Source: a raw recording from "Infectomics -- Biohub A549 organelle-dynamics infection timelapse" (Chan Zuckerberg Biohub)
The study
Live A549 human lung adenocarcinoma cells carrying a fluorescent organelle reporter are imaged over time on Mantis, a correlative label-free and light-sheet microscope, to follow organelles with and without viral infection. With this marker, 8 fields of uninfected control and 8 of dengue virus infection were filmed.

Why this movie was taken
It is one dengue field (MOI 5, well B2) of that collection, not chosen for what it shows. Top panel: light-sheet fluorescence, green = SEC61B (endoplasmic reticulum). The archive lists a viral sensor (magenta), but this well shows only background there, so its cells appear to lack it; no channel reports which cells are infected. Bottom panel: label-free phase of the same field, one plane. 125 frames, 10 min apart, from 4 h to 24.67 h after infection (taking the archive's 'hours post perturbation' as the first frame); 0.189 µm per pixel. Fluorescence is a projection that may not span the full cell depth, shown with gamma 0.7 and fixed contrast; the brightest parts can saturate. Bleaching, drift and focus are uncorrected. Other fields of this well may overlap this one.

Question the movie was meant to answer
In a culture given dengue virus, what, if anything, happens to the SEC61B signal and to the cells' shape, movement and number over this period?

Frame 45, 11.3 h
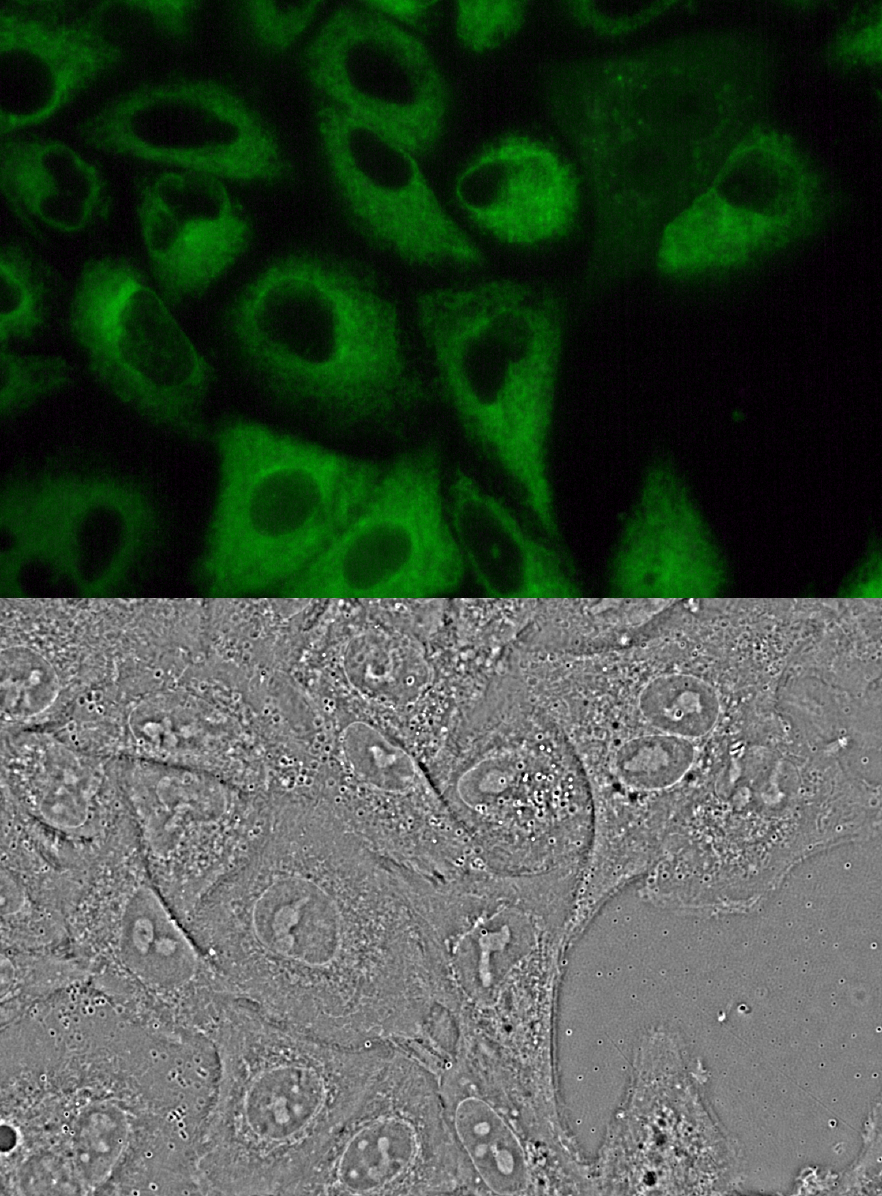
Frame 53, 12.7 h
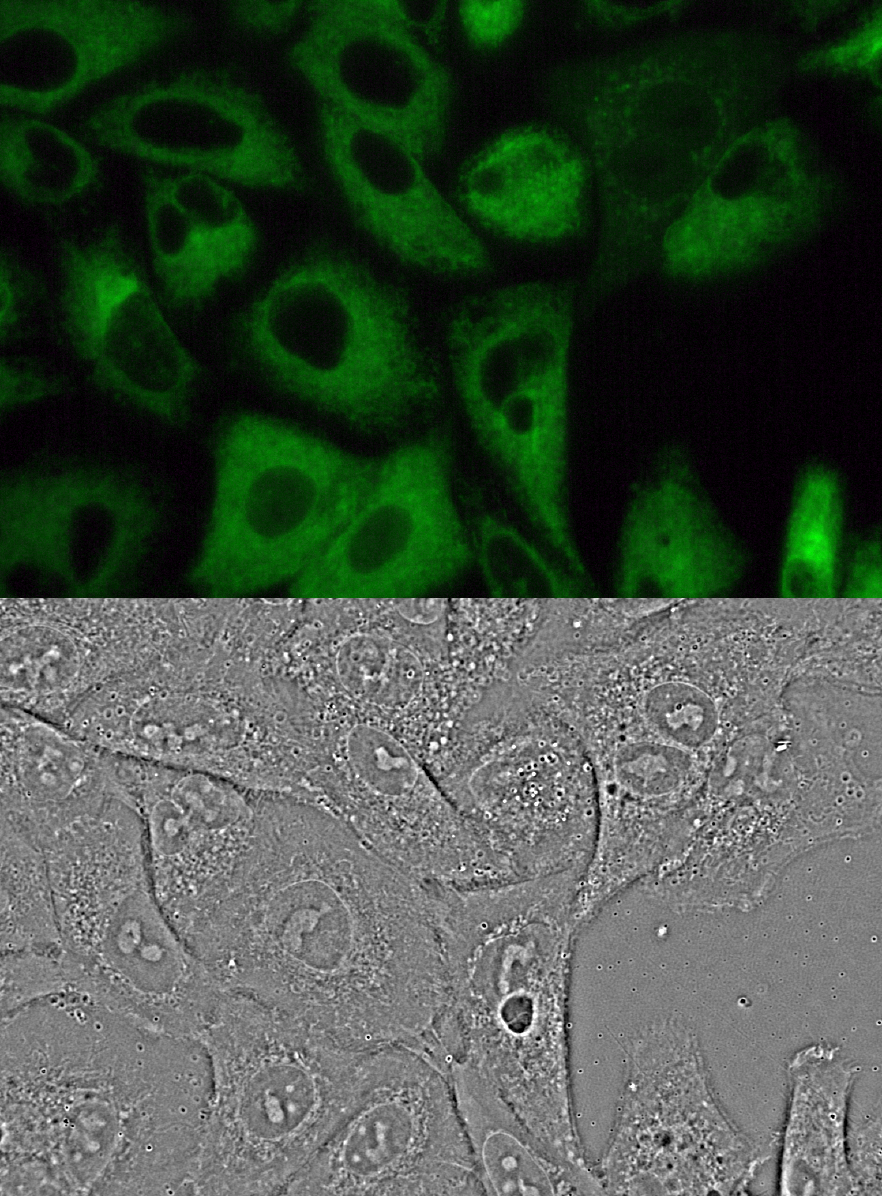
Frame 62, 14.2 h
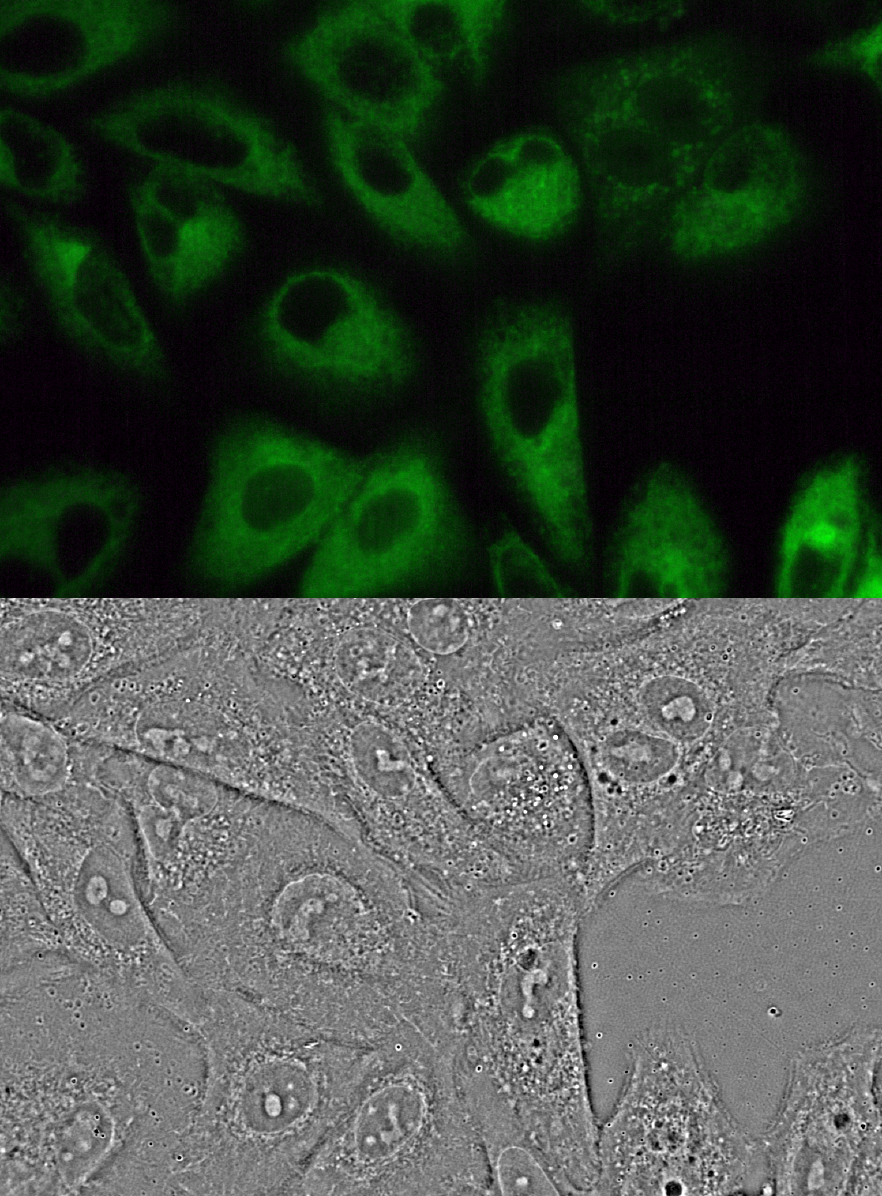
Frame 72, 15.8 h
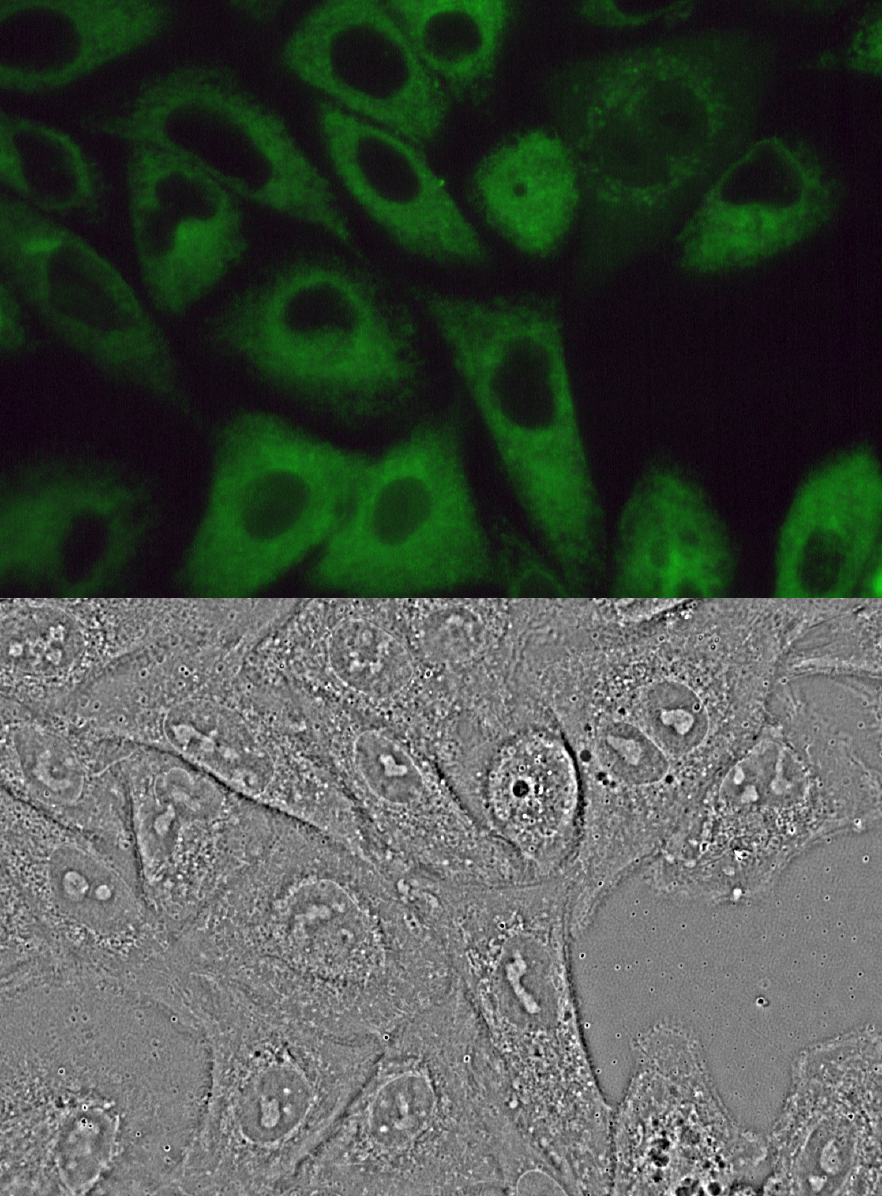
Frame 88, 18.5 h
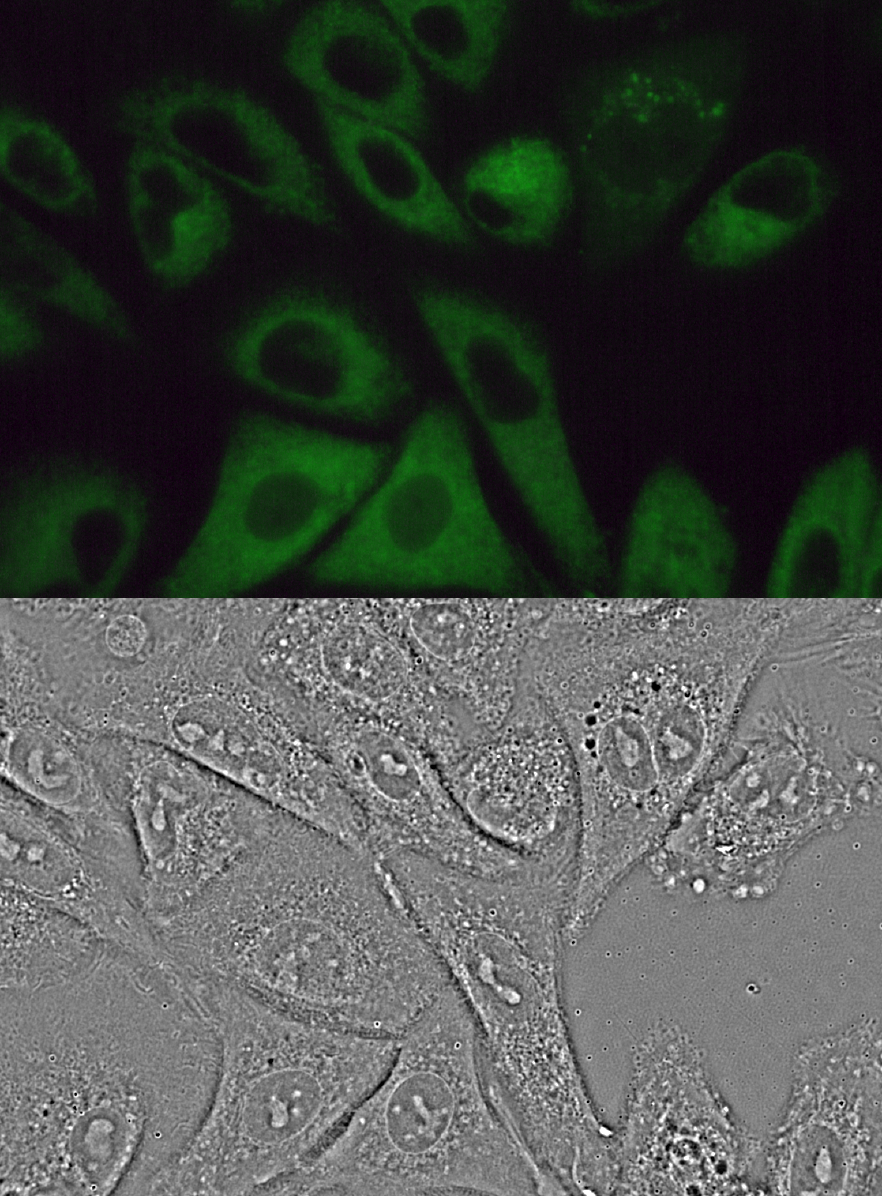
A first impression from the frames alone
Visible divisions stop after about 11 h. Seen: four divisions and one probable one fall between about 5.8 and 11.0 h. None is evident in the next 13.7 h, although most cells stay spread with intact nuclei, and deaths begin at 18.8 h. Known: A549 cells double in roughly a day, so a field this size would be expected to give several more divisions. Inference: proliferation may have halted hours before death, through dengue-induced arrest, light damage, crowding or chance. The notes treat the early divisions as evidence against a block but do not examine the later silence.

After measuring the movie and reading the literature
No divisions after 11 h; probably small numbers
In this one dengue-exposed field none of the five divisions seen falls after about 11 hours, but uninfected cells filmed the same way divide so rarely, and so unevenly, that this alone does not show that division stopped.

The observation holds; the inference is not supported. In the main dengue field, full-rate review of the phase panel shows four clear divisions and one probable one at the left edge, all between 5.5 and 11.2 h, and none from 11.3 to 24.7 h. A transient-rounding score recovers all five early events; its later hits lie at vacuoles, debris and dying cells, a few edge hits matched only roughly. Phase contrast is steady, and the phase image is one plane, so projection or averaging is unlikely to hide divisions.

How many were to be expected? The first reader assumed a one-day doubling time, which predicts about seven late divisions. Uninfected fields filmed the same way do far less. Early/late clear counts are 2/1 in B1_000001, 1/0 in B1_001000 and 0/3 in B1_000000, where one cell gives three daughters. That predicts 1.3-1.5 late divisions per field, so zero has a probability of 0.21-0.26. One of three uninfected fields has no clear late division, though an unresolved rounding or death begins there at f121. The other two still divide at 15-18 h, so no shared shutdown occurred.

The evidence against my reading should be stated. Dengue fields give 5/0, 1/0 in the same well, and 1/1 in C2, where a pair forms near 7.7 h and a probable division occurs near 13 h; C2 was read only as character maps at nominated sites. Pooled, dengue is 7/1 and control 3/4, p=0.12; main against control p=0.08, or 0.19 without the edge event. Counting one borderline control event as late gives p=0.04 pooled and 0.03 for the main field; dropping the C2 event gives 0.07; adding ambiguous events gives 0.09. All lean toward a late fall with dengue. The main field's early burst is itself improbable at control rates (P=0.0015-0.004), so divisions are clustered and these p values are optimistic; fields may also overlap and the cutoff was set after viewing.

Chance on a low, clustered rate is therefore the best reading (about 55%), with a dengue-linked fall at about 20% and light or culture at about 15%. Cause is untested: no channel reports infection, and per-cell rates across all 16 fields were not measured. Signal loss is steep in both conditions, consistent with heavy exposure; light reduces mitoses in CHO cells. A549 stress signalling to dengue begins after 12 h. No source paper exists, and searches found no division count in dengue-infected A549.

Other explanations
1. Dengue-linked late fall in division (about 20%). For: every pooled comparison leans this way; B2 fields 6 early, 0 clear late; published A549 stress response after 12 h. Against: probable division at about 13 h in C2; an uninfected field without a clear late division; no infection readout; p ranges 0.03-0.19 with the choices made. 2. Light or culture conditions (about 15% as cause of the silence; a plausible contributor to a low base rate). For: linearised SEC61B falls to 0.25-0.29 in uninfected and 0.15-0.22 in dengue fields; a death-like event in an uninfected field (f95). Against: 2 of 3 uninfected fields still divide at 15-18 h. 3. Early synchrony or clonal clustering producing the burst: part of the preferred reading, untested. 4. Crowding: unlikely, open space remains. 5. Missed divisions: unlikely inside the field, possible at edges.

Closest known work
PMC10653888 (opened, passages only) is nearest for the system: A549 with DENV4 or ZIKV, eIF2a phosphorylation after 12 h peaking at 24 h; the passages returned do not count divisions. PMC12738901 (opened, passages only) is nearest for the readout: light reduces mitoses dose-dependently, scored by label-free rounding, in CHO and HeLa, no virus. PMC10620154 (abstract only): light prolongs mitosis. PMC3360651 (abstract only): RSV matrix protein causes G1 arrest in A549. PMC11166935 (abstract only): label-free imaging of SARS-CoV-2-infected cells. Checks returned no paper counting divisions in dengue-infected A549; the search was limited. What would be left as new is the timing of a fall in dengue-exposed A549, which is not established here.

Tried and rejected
The rounding score also finds deaths, debris and moving edges, so it only nominated sites. The picture limit was reached after a check (a check and image checks showed nothing), so C2 was read only as character maps at nominated sites: a cleaving pair at f23 calibrates them, f54-58 reads as dome, cleft, flattened (probable), and other late C2 candidates (f72, f82, f83, edges) were unresolved and not counted. Controls and B2_001000 were viewed as pictures at every second frame to f119; f120-125 were only scored and the top interior hits mapped: B1_001000 f121-125 and B1_000000 f121-125 show cells retracting or rounding, division or death unresolved. Left out as uncertain: B1_000000 f53-57 and f81-83 (edges), B1_000001 f77-83 (top), B2_001000 f23-35 (ends in blebbing) and f75-79. B1_000001 f43-45 (11.0-11.3 h) straddles the cutoff; counted early, and counting it late strengthens the dengue contrast. Doubling of about 100 h in controls used an eyeballed 17 cells per field and is not relied on.

